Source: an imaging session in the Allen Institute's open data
# Somatostatin cells of visual cortex answer pictures at a strength that follows the legs and the eyes

The mouse in this session had a habit. It ran for a few seconds, stopped, licked the water spout in case a reward was due, and set off again, often with a flick of the eyes. It went round this loop about every five seconds for an hour, and the somatostatin (Sst) interneurons of its primary visual cortex followed the loop closely. Their response to an unchanged picture was twice as large during running as at rest, and grew again after a saccade, a quick eye movement. On a blank screen, neither running nor saccades did much to them.

The event that the mouse had been trained to report, a change of picture, had much less effect on the size of their average response. In this patch of cortex, the picture mattered most, deciding which Sst cells responded and how much. For a given picture, the animal's movement was the best guide to the strength of the response.

## The circuit and the experiment

Other work has established that Sst cells collect excitation from many pyramidal neurons and return inhibition, largely to pyramidal dendrites. Their excitatory synapses strengthen during a train of spikes, so sustained input recruits them best. They inhibit, and are inhibited by, a second class of interneuron, the VIP cells. In visual cortex Sst cells prefer high contrast, whereas VIP cells prefer low contrast (eLife, 2020, PMC7591255).

Here 20 Sst cells were imaged 275 µm below the surface, around the border of layers 2/3 and 4, in a 147-day-old male mouse, head-fixed on a running wheel. The cells carried the calcium indicator GCaMP6f. One of eight natural pictures flashed for 250 ms every 750 ms and repeated until another replaced it. Licking after a change earned water. Occasionally a flash was left out. Five minutes of grey screen came before and after the task, and a short film ended the session.

The mouse knew the pictures from 28 earlier sessions, but it was impatient. It caught 83 of 179 changes (46%), licked on 7 of 26 sham changes (27%), and cut short 533 of 743 trials by licking early. Those wasted licks supplied hundreds of stops and starts in front of an unchanging picture.

A response below is the rise in fluorescence 100–400 ms after a picture appears, excluding the glow of surrounding tissue and the fading signal of the previous flash. The numbers describe the 16 cells in which some picture gave a rise of at least 5%. Ranges in brackets are 95% confidence intervals.

## What the picture decides

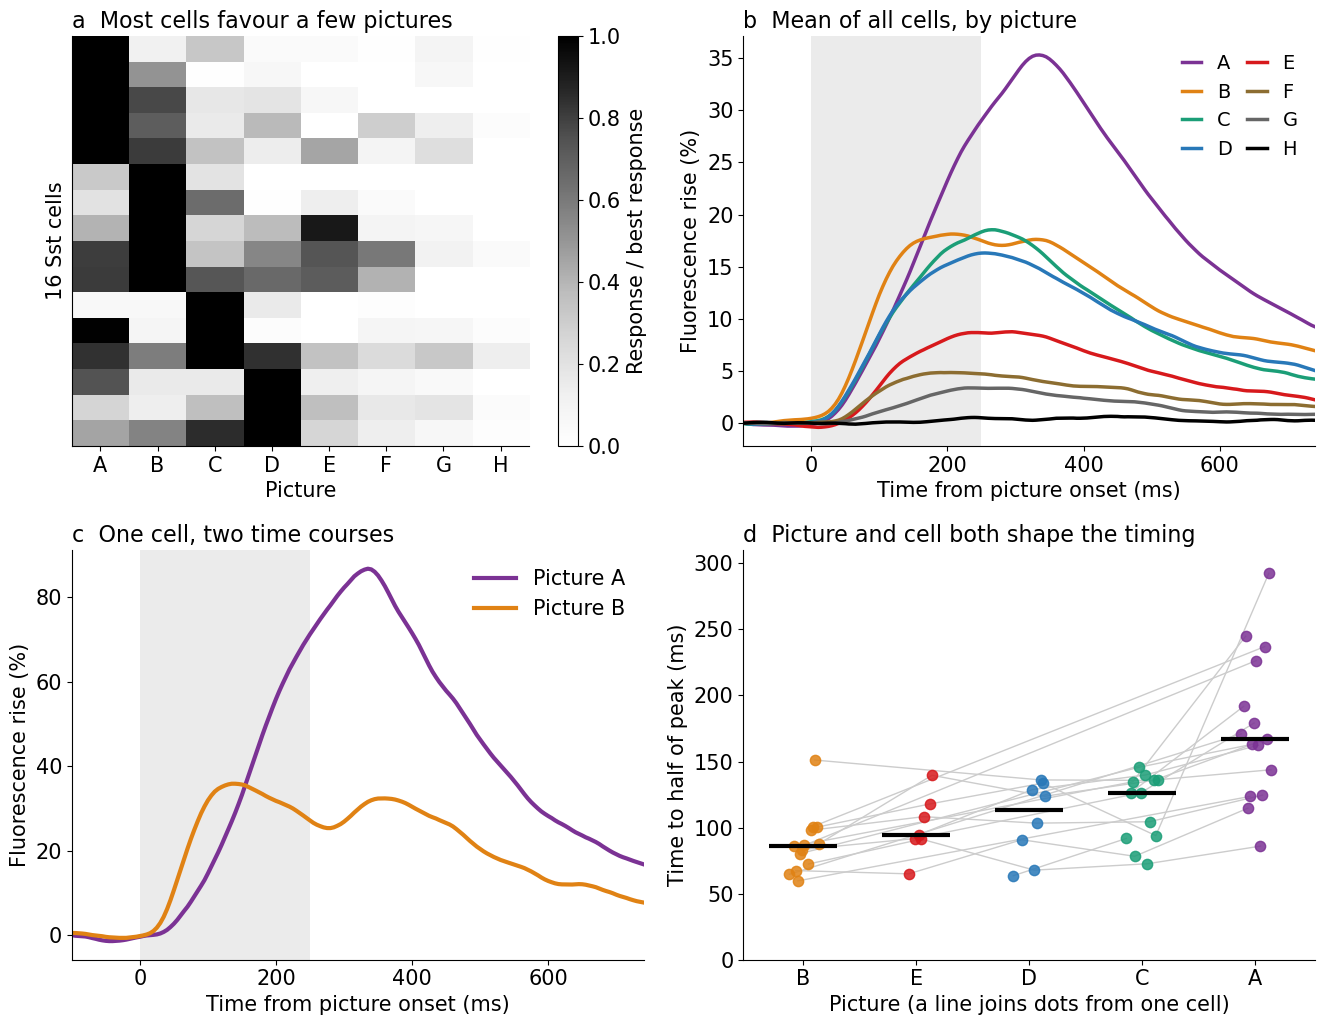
### 1. Some pictures recruit nearly every cell, and one recruits almost nothing

The pictures are lettered here from most to least effective. Picture A raised the average cell's fluorescence by 25%, pictures B to D by 14–17%, and picture H by 0.3% (panels a and b). Fifteen cells gave a rise above 5% to A, and none did so to H. Although the pictures were matched in mean brightness and all familiar, they recruited very different amounts of local Sst activity.

Within this shared bias, the cells were selective. Twelve of the 16 gave more than half their best response to only one or two pictures. Preferences were stable between the two halves of the task (median correlation 0.94), and close neighbours were no more alike than distant cells. A single flash's responses identified the picture 74% of the time on held-out trials, against 12.5% by chance.

Weak recruitment did not handicap the mouse. It caught 46% of changes to the two least effective pictures and 47% of changes to the rest.

The likely cause of the shared bias is that these cells all view about the same part of the screen, where some pictures hold strong contrast and others little. The pictures were not available to check this. The differences between cells suggest that each samples its own subset of excitatory neurons.

### 2. The same cell can be quick for one picture and slow for another

Responses reached half their peak anywhere from about 60 to 290 ms after picture onset. The median was about 85 ms for picture B and 170 ms for picture A (panel d). All 13 cells that responded to both were slower for A. Picture identity explained 43% of the variation in timing, and cell identity 17%, but this ranking rested on the unusually slow picture A. Among the other pictures, the cell explained about 50% and the picture about 20%. Large responses were no faster or slower than small ones.

One cell could therefore behave in two ways, with an early response to one picture and a long climb to another (panel c). Three cells also showed a clear second rise just after the picture disappeared, each for only one picture.

Sst inhibition is often described as late, but here its timing varied twofold with the stimulus. A plausible mechanism is that B evokes a sharp opening volley in the excitatory network, while A evokes sustained firing that builds through the strengthening synapses. Calcium accumulates, so a late half-peak can reflect longer firing as well as a later start.

## What movement adds

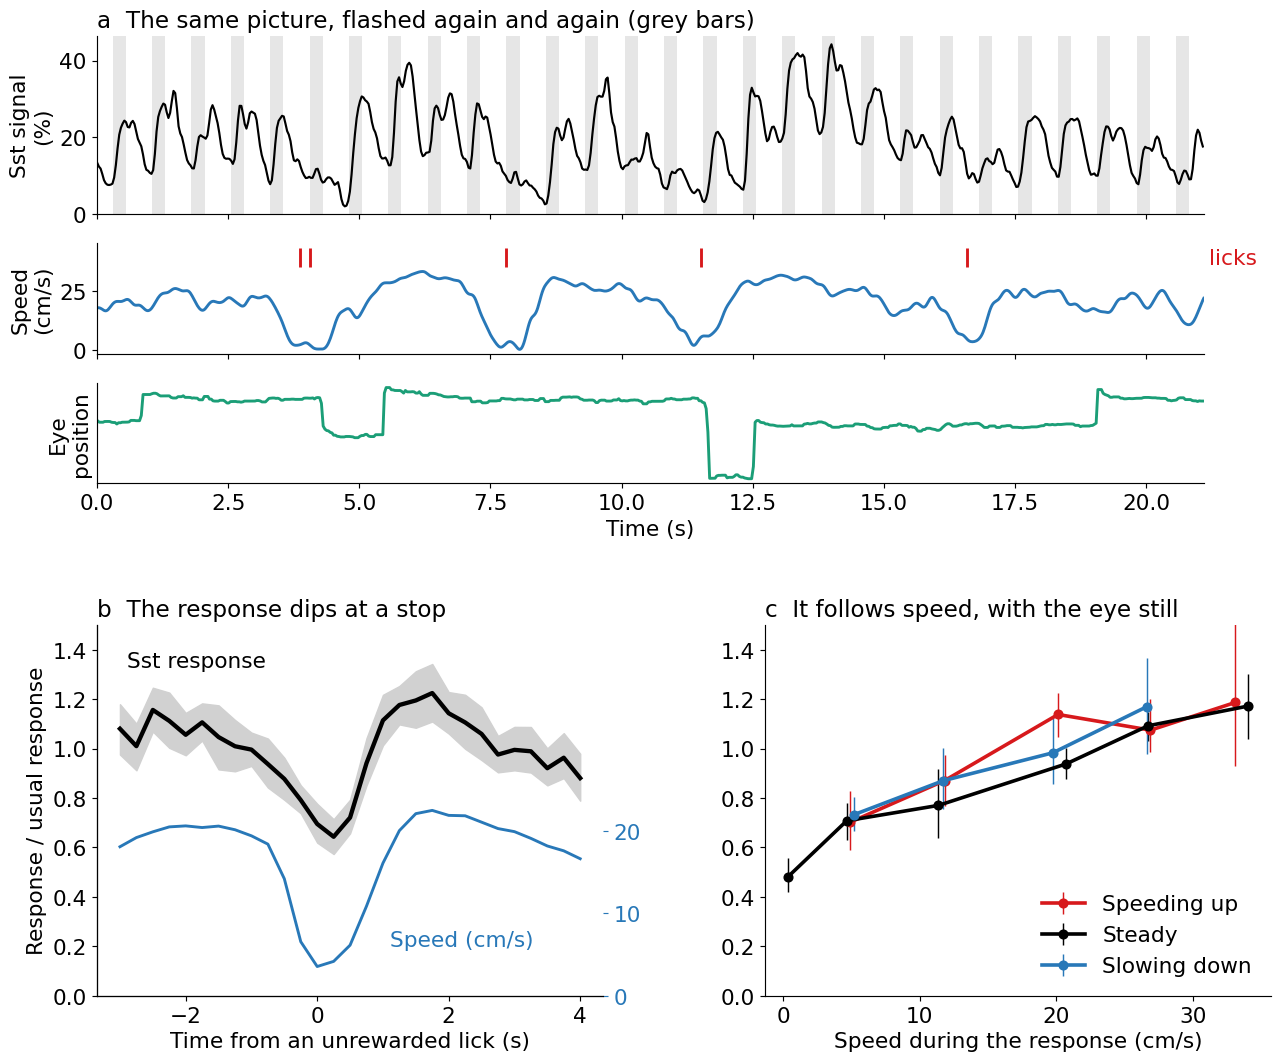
### 3. Stopping turns the response down, and starting turns it up

Responses during fast running, above 20 cm/s, were 2.2 times those at rest (1.8–2.5). Every cell followed this rule, with factors from 1.7 to 3.3. Running scaled the responses and preserved the preferences. Picture A went from 14% to 31%, while picture H stayed near zero. The cells' activity identified the picture on 81% of flashes during running and 53% at rest.

The scaling was quick enough to track the mouse's habit (panel a). Across nearly 600 unrewarded bouts of licking, responses fell to 0.64 of their usual size a quarter of a second after the first lick. They recovered within a second and peaked at about 1.2, when the mouse was at its fastest (panel b). The best guide to a response was the speed about 200 ms after picture onset, during the response itself. At a matched speed, with the eye still, responses were only 1.1 to 1.2 times larger when the mouse was speeding up than when it was slowing down (panel c). The gain of these cells thus keeps pace with the wheel to within a fraction of a second.

The running effect held in each third of the task, with small or large pupils, and on flashes free of licks and saccades. Movement of the brain under the microscope is an unlikely cause, because it should also alter resting brightness. On the grey screen after the task, running raised fluorescence by only 0.4%.

A simple account of locomotion says that running excites VIP cells, which silence Sst cells. These cells did the opposite. They agree with earlier work in which that account held in darkness, but running enlarged Sst responses to large visual stimuli (Neuron, 2018, PMC5946730). That study also found a rise on a grey screen, which was barely seen here. Running probably strengthens the visual excitation reaching these cells by more than it strengthens their inhibition.

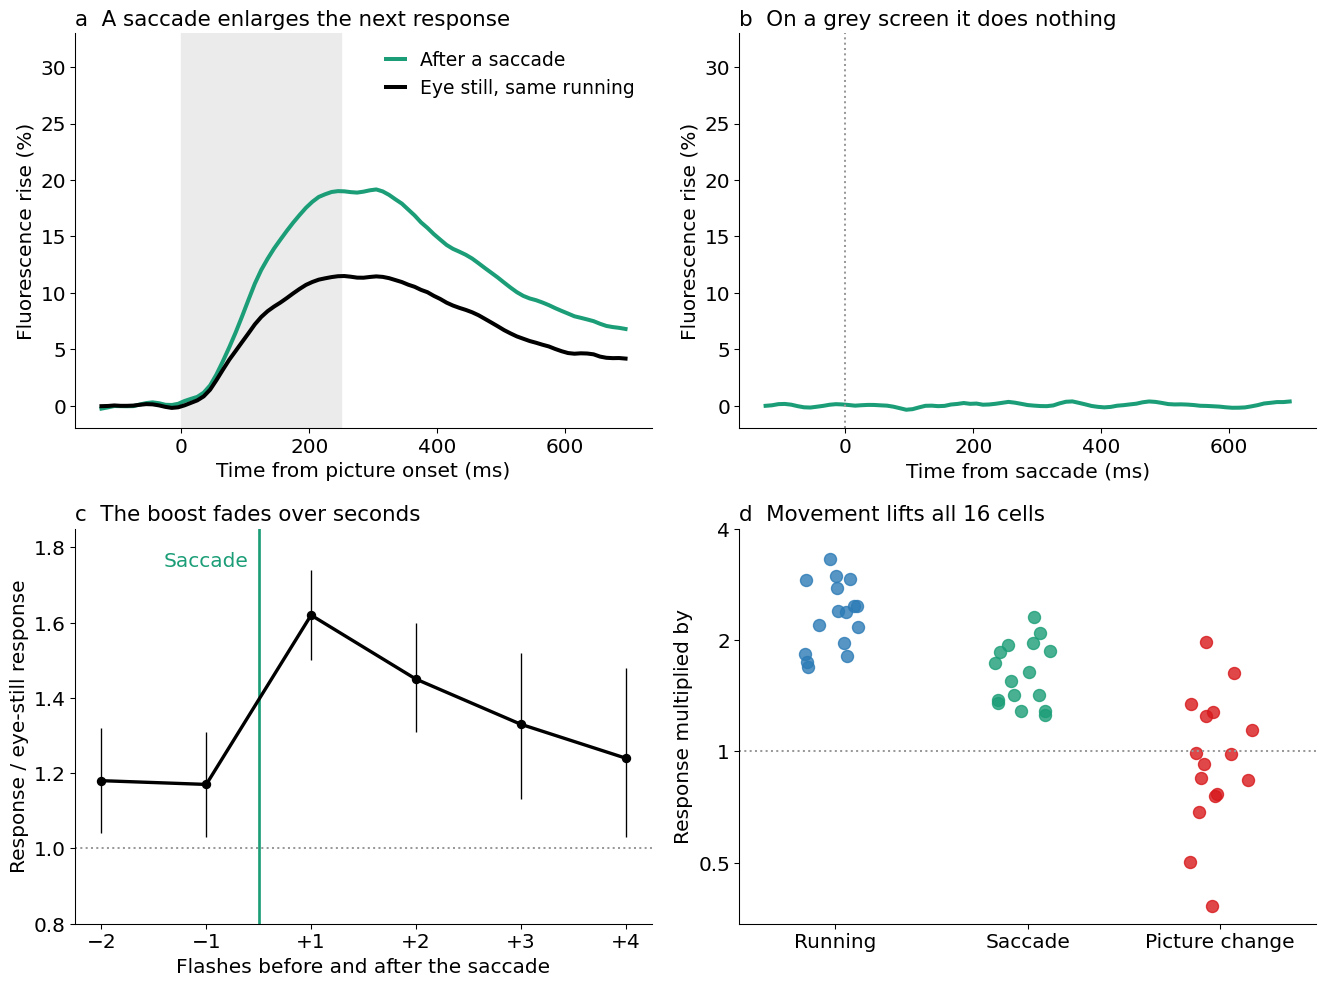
### 4. A saccade in the blank interval is followed by a larger response

The mouse made about 680 saccades during the task. Those in one direction mostly came as it set off from a stop, and those in the other mostly came in mid-run. Some fell in the grey gap between flashes, when there was no picture to sweep across the retina.

On 182 flashes that followed a lone saccade of this kind, the response was 1.6 times that expected for the same picture, speed and acceleration with the eye still (1.5–1.7; panel a). Shuffled saccade times gave 0.9–1.1. All 16 cells showed the increase (panel d). It faded over about two seconds (panel c), and sooner if no further saccade followed. It came after saccades in both directions and was still 1.5-fold in the middle of a run.

The saccade alone did not drive the population. After 113 saccades on the long grey screens, fluorescence changed by 0.05%, with a standard error of 0.12% (panel b).

Part of the increase reflects the state in which saccades occur, since responses were already raised 1.17-fold on the preceding flash. With pupil size, gaze position, licking, brain motion and recent pictures also allowed for, the factor was 1.4 (1.3–1.4). Picture identity alone predicted 51% of the flash-to-flash variance of the population response on held-out trials. Running brought this to 62%, and saccades to 66%. Pupil, licking, brain motion and slow drift together added less than one further point.

Where the eye pointed also mattered, but differently for each picture. Looking to one side rather than the other raised the response to C about 1.4-fold and lowered that to B by a quarter, as expected if the cells view a limited patch of the screen. This added two further points and did not explain the saccade boost.

One explanation of the boost is visual: a saccade moves the picture onto fresh, unadapted inputs. In its favour, saccades that returned the eye to a recent position gave a somewhat smaller boost than those to a new position, 1.45 against 1.65. Against it, small saccades worked as well as large ones. Replacing the whole picture, which should also engage fresh inputs, did less in these cells (finding 5).

The other explanation is an internal signal that accompanies the movement. Mouse visual cortex is known to receive a non-visual saccade signal from the pulvinar nucleus of the thalamus (Nature, 2022, PMC9534749). In a large survey, Sst cells had the highest share of saccade-responsive neurons of any line tested, 22% (eNeuro, 2023, PMC10506534). The pulvinar signal is brief and depends on direction, unlike the boost here. My guess is a short surge of arousal together with fresh retinal input. The session cannot separate the two, or show that the saccade itself is the cause.

## What history and context add

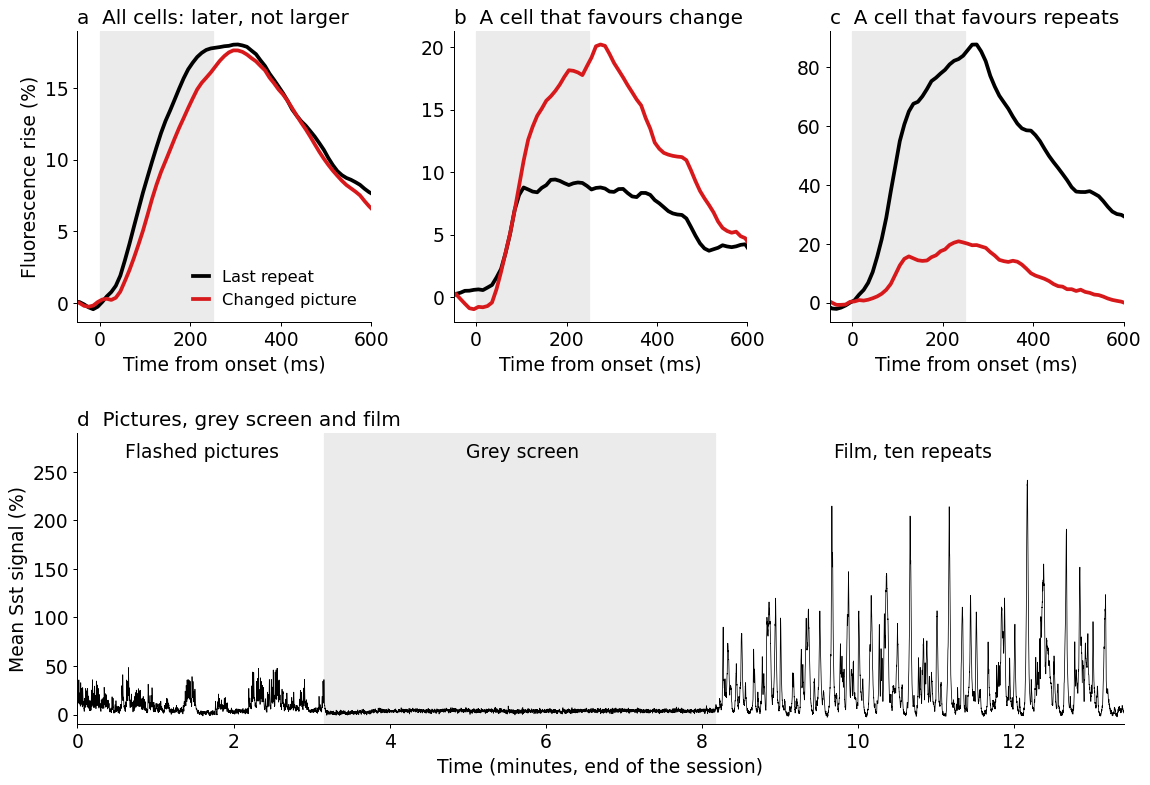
### 5. A changed picture delays the response and redistributes it among cells

The population response to a changed picture was 1.01 times its response to the same picture as a final repeat (0.90–1.14), or about 1.1 allowing for the mouse already braking. But it reached half its peak 24 ms later (15–34 ms; panel a, for the five most effective pictures), and 14 of 16 cells were delayed. Leftover calcium is unlikely to explain this. The response to a change also lagged, by 16 ms, the response after a skipped flash, which starts from a similarly low level.

The flat average hid opposite behaviours. With movement allowed for, two cells clearly favoured the change, by factors of 2.3 and 1.4. Four clearly favoured repeats, giving only 0.4–0.7 of their usual response to a change. The strongest change cell was among the least selective for pictures (panel b). The strongest repeat cell responded well to just one picture, and only weakly when that picture first appeared (panel c). Pictures differed too: a change to B gave 0.7 of the usual response, while changes to the weak F and G nearly doubled theirs. Over the next eight flashes the population ran about 25% above its eventual level, so it adapted only mildly.

Two results qualify the flat average. If the fading signal of the previous flash is ignored, the estimate for a change can reach 1.2, and about 1.5 if only distinct calcium events are measured. And the surrounding tissue, which presumably contains the branches of many other Sst cells, responded 1.3 times more to a change. These few cell bodies may under-represent the cells that favour change.

The cells showed no sign of expecting a picture. During 168 omitted flashes, none became more active, and their signals simply decayed. The following response was about 23% smaller, although this drop disappears if the fading signal is ignored.

Both weakening and strengthening forms of adaptation are known among interneurons of visual cortex (Nature Communications, 2022, PMC8873261). Here a recent flash may prime the pathway for that same picture, so that Sst cells answer sooner the next time. If so, a changed picture would enjoy a slightly longer moment before dendritic inhibition arrives. That consequence is a guess, since no pyramidal cells were recorded.

### 6. The cells do not foretell a hit, but they are subdued during the reward

Responses to changes that the mouse caught were 0.96 times those to changes it missed (0.78–1.18), and the delay was the same in both. This is a weak test of perception, because half of the misses were followed by a lick that came just too late.

The difference came afterwards. Over the next three flashes, while the mouse drank, responses were only 0.56 of those after a miss (0.47–0.66). Movement accounts for part of this, as the drinking mouse moved at 5 cm/s against 14 cm/s after a miss, and made fewer saccades. Yet with all measured movement allowed for, responses during drinking remained about 30% lower than after a miss.

The pupil narrowed during those seconds. The simplest reading is that drinking is a brief state of low visual gain. Reward-related inhibition from VIP cells is another possibility, which this recording cannot test.

### 7. The cells are almost silent on grey and far more active during a film

On the opening grey screen, the average cell produced 0.3 detectable calcium events per minute, even though the mouse ran 96% of the time. The rate was 8 per minute during the task. When the flashes ended, activity fell away with no rebound and no continuation of their rhythm, to 0.05 events per minute. During the film it rose to 49 (panel d). Isolated spikes can escape detection, so these figures compare conditions and are not firing rates.

The median cell's best moment in the film evoked 2.7 times its peak response to its best picture, and 15 of 16 cells peaked higher in the film. Part of this is calcium building up during longer stimulation, since the steepest rise over about the length of a flash was only 1.6 times larger. Even the four dim cells that barely answered the pictures gave rises of 51–78%. The mouse ran at about the same mean speed during film and task. Its pupil was nearly as wide during the silent grey period just before the film as during the film itself, so arousal alone is unlikely to explain the difference. Running still enlarged the responses to matched film frames, by about 1.6 times.

Familiar gratings are known to recruit Sst cells more than novel ones (Journal of Neuroscience, 2021, PMC8287992). Yet after 28 sessions these pictures used only part of the cells' range. The film offers continuous motion and many more patterns, and probably supplies the sustained excitation that their synapses favour. It also came last. The comparison is therefore no test of familiarity.

## What this session suggests

In this mouse, Sst activity behaved roughly like a product of two terms. One was visual, selective and close to zero without a suitable picture. The other was shared by all the cells and moved within a second as the animal stopped, started and made saccades. A reasonable guess is that this keeps dendritic inhibition in proportion to excitation as movement turns the visual input up and down.

These are 16 cells in one plane of one animal, and neither their inputs nor their targets were recorded. They do show that the Sst response to a familiar picture is not a fixed quantity. It can differ twofold between flashes a few seconds apart, according to what the animal is doing.

